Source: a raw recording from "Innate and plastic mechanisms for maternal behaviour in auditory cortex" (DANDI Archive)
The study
Pup mice away from the nest emit ultrasonic distress calls, and virgin females can learn to retrieve them while co-housed with a mother and litter. The authors image calcium in excitatory or inhibitory neurons of female auditory cortex during tones, recorded calls and calls morphed in tempo, to ask how much call sensitivity is innate and how experience and oxytocin shape it.

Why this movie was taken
It is one of many recordings. Mouse NV120 (C57BL/6) is a pup-naive virgin never co-housed with pups, a control for hearing calls under the microscope on 3 consecutive days; this is day 1. Morphed calls (changed interval between syllables) were played, but sound times are not stored. One grey panel shows two-photon imaging in vivo of a calcium indicator (type not recorded) in excitatory neurons; a cell brightens as calcium rises with firing. Excerpt: raw frames 1099-1332 of 2020, about 0.26 s apart, 58.11 s. A 7-frame running mean (1.8 s) and 1.3 px smoothing blur brief or fine events; contrast is fixed. Motion and bleaching are uncorrected, flickering grain is photon noise, scale is unknown, and the view may be rotated or mirrored.

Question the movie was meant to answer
Do excitatory neurons in a pup-naive female respond to calls of altered tempo, and which cells, when and how strongly?

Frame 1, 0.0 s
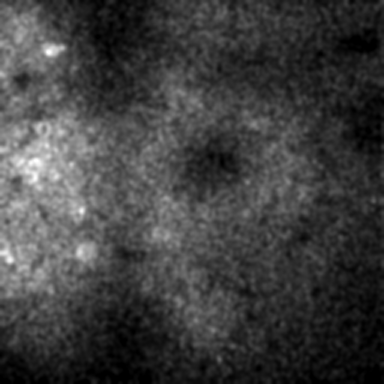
Excitatory neurons of the auditory cortex sit here in a felt of their own dendrites and axons, all carrying a calcium indicator. In auditory cortex generally, thalamic and local excitatory input drives spikes, voltage-gated channels admit calcium, and pumps and buffers clear it over about a second, so a responding cell should brighten quickly and fade more slowly. Inhibitory neurons, unlabelled here, help set which call rhythms get through. The experiment asks whether a female without pup experience already has cells that respond to calls, and whether changing the interval between syllables alters that response.

At this moment the tissue gives a resting picture against which to judge change. Labelled neuropil and cells are clearest on one flank: a small ring, probably a soma whose nucleus excludes indicator, a rounder, more evenly filled cell body, and several compact bright spots that could be active cells, processes or strongly expressing debris-like structures. One frame cannot separate high calcium from high expression. The dark patches are probably blood vessels, or shadows of vessels above, and the rest of the field is dim and poorly resolved, so silence there could simply mean weak labelling or lost light.

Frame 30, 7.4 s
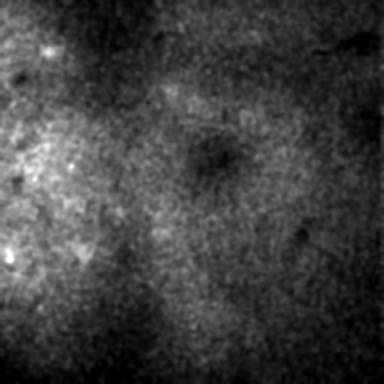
The cortex is mostly at rest, with two modest signs of activity. A small soma-sized structure at the neuropil's edge, just above the lower-flank soma, is visible at the start and fades into the neuropil by about 2 s, as a neuron clearing calcium after earlier firing would. Then the whole labelled field brightens by about 7% around 5.5 s and has partly fallen back by 7 s. A shared rise in the neuropil, where many dendrites and axons add their calcium, would look like this, but a passing change in excitation light or in the tissue could too.

The lower-flank soma keeps its brightness. Its outline flickers between ring, compact and wedge forms, but no more than photon noise does elsewhere in the neuropil, so neither a nuclear gap nor a change of depth can be read from it. The bright cluster's gain around 3.6 to 4.9 s is also within that noise. The vessels stay in place. Only from about 6 s does the fine texture match its usual pattern less well, which suggests a brief movement of the tissue. Without sound times, none of this can be tied to a call.

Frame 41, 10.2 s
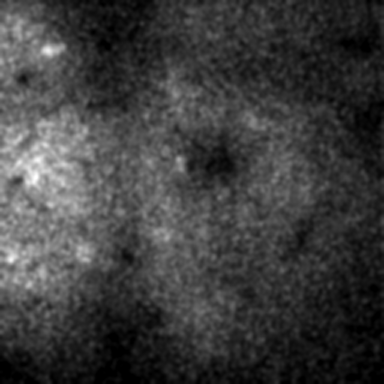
Several excitatory structures brighten within about a second of one another, probably a shared burst of activity. A patch above the central vessel and a small structure between the vessel and the bright neuropil rise first and peak near 8.2 s. The soma at the vessel's far upper edge shows as a faint ring at about the same time. A narrow structure on the vessel's near flank follows, peaks around 9.2 s and is still clear at 10.2 s. The first two are mostly gone by about 9.7 s, so the signals rise together but clear at different rates, as separate calcium transients would.

A change of focus is the weaker explanation. The tissue is displaced by less than a twentieth of a soma's width, the lower-flank soma and bright cluster change no more than photon noise, and the fine texture is back to its usual match by 8.4 s, while these signals are still high. It matched less well from about 6 to 8 s, so a brief movement probably came just before. In other mice, small twitches, spontaneous or sound-triggered, accompany changed firing in some auditory cortex neurons [PMC13326863]. The group could therefore be responding to a sound, to a movement or to both.

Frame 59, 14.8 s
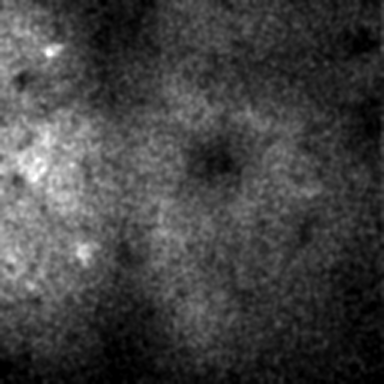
The narrow structure on the vessel's near flank is losing the signal it gained near 9 s, slowly enough to suggest calcium clearance, perhaps with some continued firing. It falls to about half by 11.5 s, holds there until roughly 13 s and fades further by 14.8 s, while the tissue stays in place and its fine texture keeps its usual match.

No neuron fires strongly. The cell or process between the lower-flank soma and the central vessel gains modestly around 11 to 12.5 s and has settled by 14.8 s, which could be a weak transient. The lower-flank soma looks brighter and more wedge-like near 14 s, but this change stays within photon noise, so neither sustained firing nor a new slice through the cell is needed to explain it.

From about 14 s the whole labelled field brightens by 3 to 4%, a smaller version of the rise near 5.5 s. It could again be shared neuropil activity. Nothing here can be assigned to a call.

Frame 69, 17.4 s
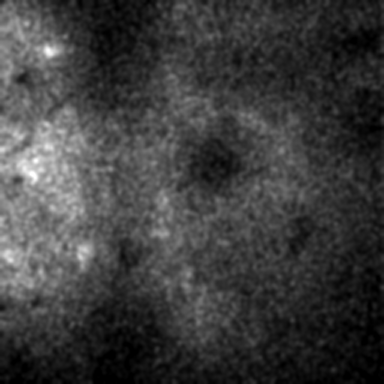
The field-wide brightening peaks at about 15.5 s and is gone by 17.4 s, while no single excitatory neuron gives a clear response. Shared neuropil calcium would rise and fall like this without any one soma standing out, although a change in excitation light cannot be excluded.

The cell or process between the lower-flank soma and the central vessel drops to its weakest level near 16 s and then becomes more distinct again by 17.4 s. That gain is small and only restores its usual brightness, so it is poor evidence of firing. The bright cluster's spots and the lower-flank soma keep changing outline, but no more than photon noise, and the tissue has not moved. Steady indicator expression probably explains most of their light. A pinpoint in the upper neuropil from about 15.1 to 16.6 s lasts just one averaging window, so it is probably a one-frame flash rather than neuronal calcium. No tempo response can be inferred.

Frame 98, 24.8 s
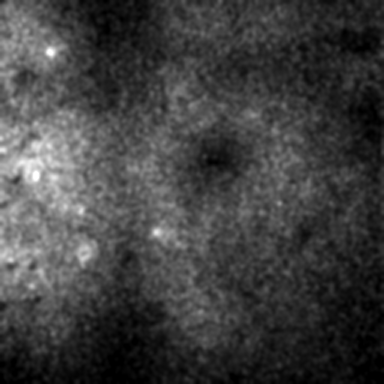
An excitatory cell or process between the lower-flank soma and the central vessel gives a probable calcium transient. It is near its resting level at 23.6 s and roughly twice as bright by 24.8 s, with a compact bright part and a fainter extension beside it. Spike-driven calcium entry could raise it this fast; averaging stretches the rise over nearly two seconds.

A focus change is unlikely, because the tissue stays in place, its fine texture keeps its usual match, and the neighbouring lower-flank soma does not brighten beyond noise. That soma looks ring-like at 24.8 s, but such outlines come and go with photon noise, so its nucleus is not clearly resolved. A second small spot emerges beside the neuropil by 24.8 s, where a structure faded at the start.

Before this the field brightens by about 3% around 20 s, dims to its lowest near 23 s and rises again from 24 s. The transient therefore begins together with a shared rise, which a sound, a change in arousal or spontaneous network activity could each produce. No call can be assigned.

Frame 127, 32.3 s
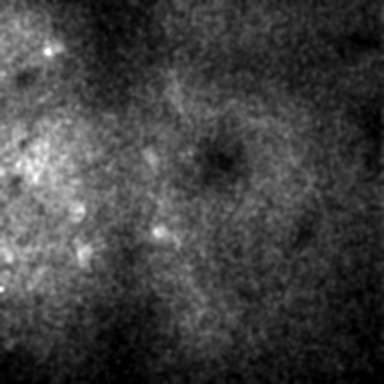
An excitatory neuron at the edge of the bright neuropil now gives the best evidence of firing so far, with two similar calcium rises about 5 s apart. The small spot that emerged beside the neuropil at 24.8 s fills out to soma size and brightens sharply by 26.1 s, shrinks by 27.4 s and is lost by about 28.7 s. It is equally bright by 31.0 s and has faded by about half, with a broken ring outline, at 32.3 s. Spike-driven calcium entry followed by clearance fits both. Movement does not: the tissue stays in place, and the lower-flank soma stays close to its noise range.

The cell or process nearer the central vessel does not follow it exactly. It dims as the first rise peaks, keeps a moderate signal, then brightens with the second, starting about half a second later and peaking near 31.7 s. Another patch beside the vessel appears with it by 32 s. The labelled field also brightens by a few percent around 26 and 31.5 s. Several cells may therefore share a common input here, while still responding with their own strength and timing. Without sound times, none can be called tempo-responsive.

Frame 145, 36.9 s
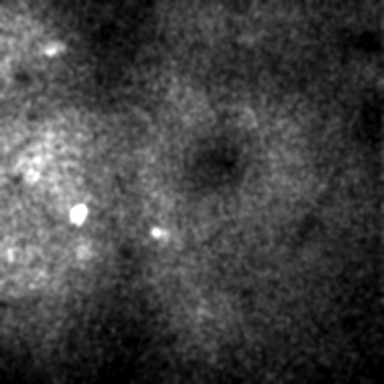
The excitatory neuron at the neuropil's edge now fires strongly, almost certainly a burst, giving the clearest calcium response so far. Its broken ring fades into the neuropil by 34.6 s, a small spot returns at 35.3 s, and the whole soma is intensely bright at 36.1 s and still so at 36.9 s. Display saturation hides its peak and any nuclear gap. Movement cannot readily explain this: the lower-flank soma stays dim, and the vessels and bright cluster change only modestly.

The cell or process nearer the central vessel probably has its own transient, dimming at 33.0 s, peaking around 34.6 to 35.3 s and partly declining by 36.9 s. Its earlier peak suggests sparse, separately timed activity rather than a shared focus shift.

The edge neuron's rises near 26, 31 and now 36 s are about 5 s apart, which could reflect repeated sounds or spontaneous bursts. Without sound times, tempo sensitivity remains untested.

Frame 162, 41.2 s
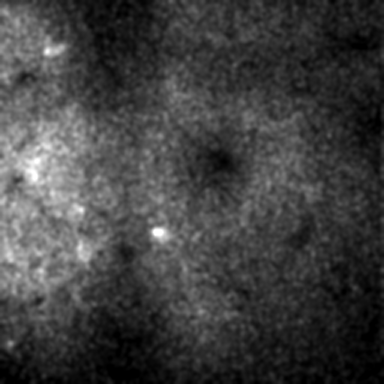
The excitatory neuron at the neuropil's edge is clearing the calcium from its burst. Its soma stays saturated to 37.6 s, shrinks through 38.4 and 38.9 s, is a small spot by 39.7 s and only a faint patch by 41.2 s. Once firing slows, buffers, pumps and exchangers should lower calcium over this kind of time, although saturation and averaging prevent a true decay measurement. The lower-flank soma keeps its brightness nearby and the tissue stays in place, so focus loss is unlikely to explain the fall.

The structure nearer the vessel behaves differently. After its dip near 36.4 s it regains brightness by about 37.4 s and holds it to 41.2 s, which suggests renewed or continued firing. The soma at the vessel's far upper edge, faintly ringed near 8 s, gives its own smaller transient, rising from about 37 s, peaking at 38.4 s and halving by about 39.2 s. The three structures therefore overlap without sharing one time course.

The edge neuron shows no new rise by 41.2 s, weakening the suggested 5 s rhythm in this cell.

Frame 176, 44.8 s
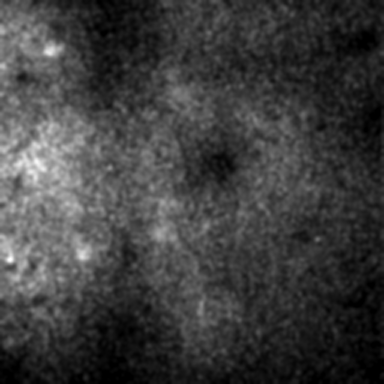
The structure nearer the central vessel finally loses its signal, most likely because firing stops and calcium is cleared. It stays bright to about 42.5 s, dims through 43.0 and 43.5 s, and is only a broad, faint patch by 44.3 to 44.8 s. Half the extra signal is gone in roughly a second and a half, a pace that suits pumps and buffers, although averaging blurs it. The tissue does not move measurably meanwhile, and the lower-flank soma, bright cluster and vessels change no more than photon noise, so a depth shift is not needed. A small change in depth too slight to alter the rest of the field remains possible.

The edge neuron's last faint patch merges into the neuropil by about 43.0 s with no new rise, so about 8 s have passed since its burst, further weakening the 5 s rhythm in this cell. The labelled field nevertheless brightens slightly around 42 s.

A pinpoint seen beside the neuropil from 42.5 to 44.0 s lasts just one averaging window, so it is probably a one-frame flash rather than neuronal calcium.

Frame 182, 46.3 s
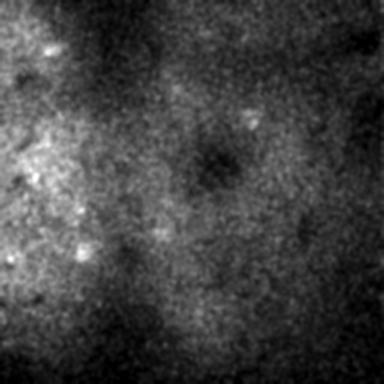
Several excitatory structures begin to brighten together, probably the start of a shared response. From about 45.5 s the labelled field rises by a few percent. A small spot returns at the neuropil's edge by 45.8 s, at the neuron that burst near 36 s. The soma at the vessel's far upper edge, which brightened near 8 and 38 s, emerges at 46.1 s and is brighter at 46.3 s. Its return at the same place favours repeated firing of one cell.

The tissue is still in its usual position and its fine texture keeps its usual match, so a shift in depth is not needed to explain these gains. The averaging window also spreads any abrupt rise over nearly two seconds, so part of what shows here may come from firing slightly later. The lower-flank soma also looks brighter, at the limit of what photon noise produces, and may take part weakly. The unlabelled slit and dark patch change only within noise.

The structure nearer the vessel contracts to a small, weak patch without a new rise. A sound could drive this grouping, but so could arousal or spontaneous network activity, and no tempo response can be assigned.

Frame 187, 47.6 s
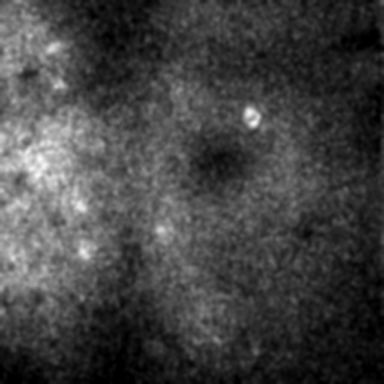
An excitatory neuron at the vessel's far upper edge fires here, giving the strongest response since the 36 s burst. The weak patch of 46.3 s brightens steadily and closes into a crisp ring by about 47.1 s, still gaining at 47.6 s. The dark centre is probably a nucleus that excludes indicator, so this is a soma, and its cytoplasm is filling with calcium. Averaging over 1.8 s would stretch an abrupt rise into a ramp like this one.

It is not alone. The edge neuron rises too, to roughly four times its resting contrast near 47.1 s, much more weakly than at 36 s. A small spot lights up in the upper neuropil, and the labelled field gains several percent. About 11 s separate this edge-neuron rise from the last, twice its earlier spacing.

The tissue now also slides sideways, from about 46.6 s, by roughly a quarter of a soma's width by 47.6 s, and this is the first clear displacement of the recording. The neuronal rises were already visible at 46.1 to 46.3 s, before it appeared, and sideways motion alone would not brighten them. A sound that startles the animal, or a spontaneous movement with arousal, could link the two, but this is a guess.

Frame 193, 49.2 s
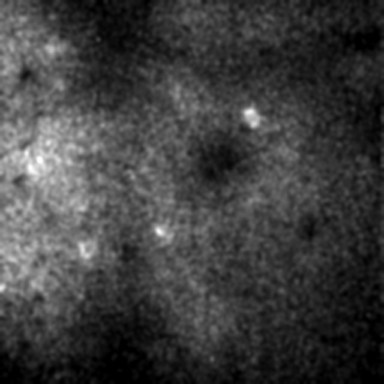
The neuron at the vessel's far upper edge holds its raised calcium while the tissue is displaced. Its signal peaks around 48.6 s and is only slightly lower at 49.2 s. Its ring looks crisp to about 48.1 s and more compact afterwards. Motion within the averaging window would blur a nuclear gap in this way, so the closing centre does not by itself show a new slice through the cell. The sustained signal suggests continued firing or slow clearance.

The sideways shift is largest near 48.1 s, somewhat over a quarter of a soma's width, and partly relaxes by 49.2 s. A bright structure in the upper outer neuropil dims meanwhile, so a small change of depth may accompany it. The lower-flank soma's cup-like shape is within what noise and motion blur can produce.

The edge neuron's small rise is lost by about 48.6 s, without growing into a burst. The upper neuropil spot fades by nearly half from its 48.1 s peak. The structure nearer the central vessel dips near 48.4 s, then clearly brightens by 49.2 s. It has fired before while the tissue was still, so a new transient is the likelier reading, though a returning focus could add to it.

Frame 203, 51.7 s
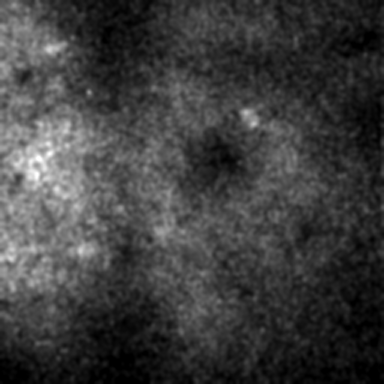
Two excitatory structures now lose calcium at different speeds, while the displaced tissue stays roughly where it settled. The structure nearer the vessel peaks near 50 s and falls to a faint patch by 51.7 s, so its transient lasted only about two seconds, much shorter than its 34 to 42.5 s episode. The neuron at the vessel's far upper edge fades more gradually, keeping a compact, two-lobed shape and losing more than a third of its contrast. Clearance after firing explains both, and the unequal speeds argue against one shared loss of focus.

No abrupt change of position accompanies these falls; the field only creeps by a small fraction of a soma's width. The bright cluster's small ring and the slit above it vary no more than they did earlier from photon noise. A slow change of depth cannot be excluded, since the fine texture matches the earlier pattern slightly less well than before the movement.

The small structure between the vessel and the neuropil that brightened near 8 s shows a weak rise peaking near 51 s. The edge neuron stays quiet. No new burst appears, and no call response can be assigned.

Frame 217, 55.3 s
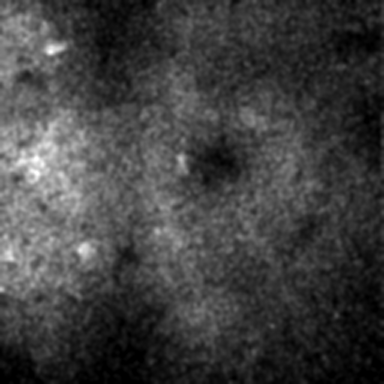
A narrow structure on the central vessel's near flank brightens, probably a real calcium rise. It emerges at about 54 s, is distinct by 54.8 s and still bright at 55.3 s. It lies where a structure brightened at 8 to 10 s, reaches a similar strength, and its slender shape suggests a process or the edge of a soma. The tissue shifts by only a small fraction of a soma's width over these seconds, too little to bring a new structure into view sideways, although a small change of depth cannot be excluded. The labelled field also brightens by about 5% between 53 and 55.3 s, so this local rise again accompanies a shared one.

The neuron at the vessel's far upper edge keeps fading, to a broad faint patch by 55.3 s. Its contrast declines smoothly, which suits calcium clearance.

The lower-flank soma looks brighter and more compact, but within photon noise, and the small rings in the bright cluster are no more reliable. Pinpoints in the upper field near 52 to 53 s last about one averaging window and are probably one-frame flashes. The edge neuron stays quiet, and no call response can be assigned.

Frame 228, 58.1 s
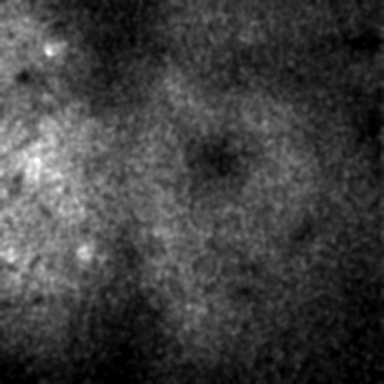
The narrow structure on the central vessel's flank loses its signal, most likely as calcium is cleared after a brief event. It stays distinct to about 55.8 s, weakens through 56.3 and 56.8 s and is barely visible from 57.3 s. Its stay above half strength, about 2 s, barely exceeds the averaging window, so the underlying event may have been very short. Meanwhile the tissue drifts smoothly back toward its original position, and its fine texture again matches the earlier pattern, so lost focus is the weaker explanation.

The bright cluster's merging rings, the slit above it and the lower-flank soma change only within photon noise. The neuron at the far upper edge fades into the neuropil, completing a decline that took about 9 s. The labelled field brightens slightly around 56 s and then dims. A pinpoint in the neuropil from 55.8 to 57.3 s lasts exactly one averaging window and is probably a one-frame flash.

No new burst appears, so the edge neuron's response near 36 s remains the strongest evidence of firing. Sparse activity in a pup-naive female is shown, but without sound times, call or tempo sensitivity is not.

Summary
Excitatory neurons of auditory cortex integrate thalamic and local input. Their spikes admit calcium, which buffers and pumps then clear, so each burst should leave a brief rise in indicator signal. Over 58 s this pup-naive cortex showed sparse activity in a few structures on a mostly steady background. Near 8 s several structures around the central vessel brightened within about a second of one another. The neuron at the neuropil's edge rose near 25.5 and 30 s, burst strongly at about 35.5 s, and rose weakly again near 46.5 s. A structure nearer the vessel had transients near 24, 30.5 and 49 s and a long one from 34 to 42.5 s. A soma at the vessel's far upper edge rose near 8, 38 and, most strongly, 47 s, forming a crisp ring around its probably indicator-poor nucleus. A narrow structure on the vessel's flank rose near 8 and 54 s. The tissue held its place, within a twentieth of a soma's width, until about 46.5 s. It then slid sideways by over a quarter of a soma's width and partly returned. Apart from a brief disturbance at 6 to 8 s, no shift in depth is evident before that, and the flickering outlines of the steady soma and cluster are photon noise.

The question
Not answered for calls; partly answered for activity. At least one excitatory neuron almost certainly fired: the edge neuron near 36 s, saturated at 36.1 to 37.6 s and nearly gone by 41.2 s, after two earlier rises of similar size to each other. The structure nearer the vessel and the upper-edge soma very probably fired too, since they changed while the tissue was still. They and the vessel-flank structure also brighten in other recordings of the same field in this mouse, while the lower-flank soma stays steady. Without sound times, none can be called evoked, let alone tuned to tempo. Strength is also unmeasured, because saturation and averaging distort amplitude. The quiet cells do not show insensitivity, since much of the field is dim. One animal on one day cannot show an effect of experience.

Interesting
1. The cells mixed shared and private timing. Groups rose together near 8 and 46 to 47 s, but the edge neuron, the structure near the vessel and the upper-edge soma otherwise peaked at different times. This could mean sparse coding of different sounds with occasional common input, or spontaneous firing. I am moderately confident in the timing. Traces aligned to sound times, with silent trials, would test it.

2. The whole labelled field brightened by a few percent about every 5 s, with some beats weak or missing, and the edge neuron's first three rises were also about 5 s apart. A similar spacing appears in this mouse's recording with unmodified calls, but not clearly in its other tempo-morphed recording. Repeated sounds could pace neuropil activity this way, yet the cells as a group did not keep the beat, and slow network or body rhythms would fit too. My confidence is low to moderate. The stimulus log would settle it.

3. Activity and movement came close together twice. The 8 s group followed a brief disturbance of the tissue, and the 46 to 47 s group began just before the sideways slide. In other mice, twitches, spontaneous or sound-triggered, accompany changed firing in some auditory cortex neurons [PMC13326863], so movement, arousal and sound are hard to separate here. The link is a guess from two events. Simultaneous body, whisker and pupil video with sound times would test it.

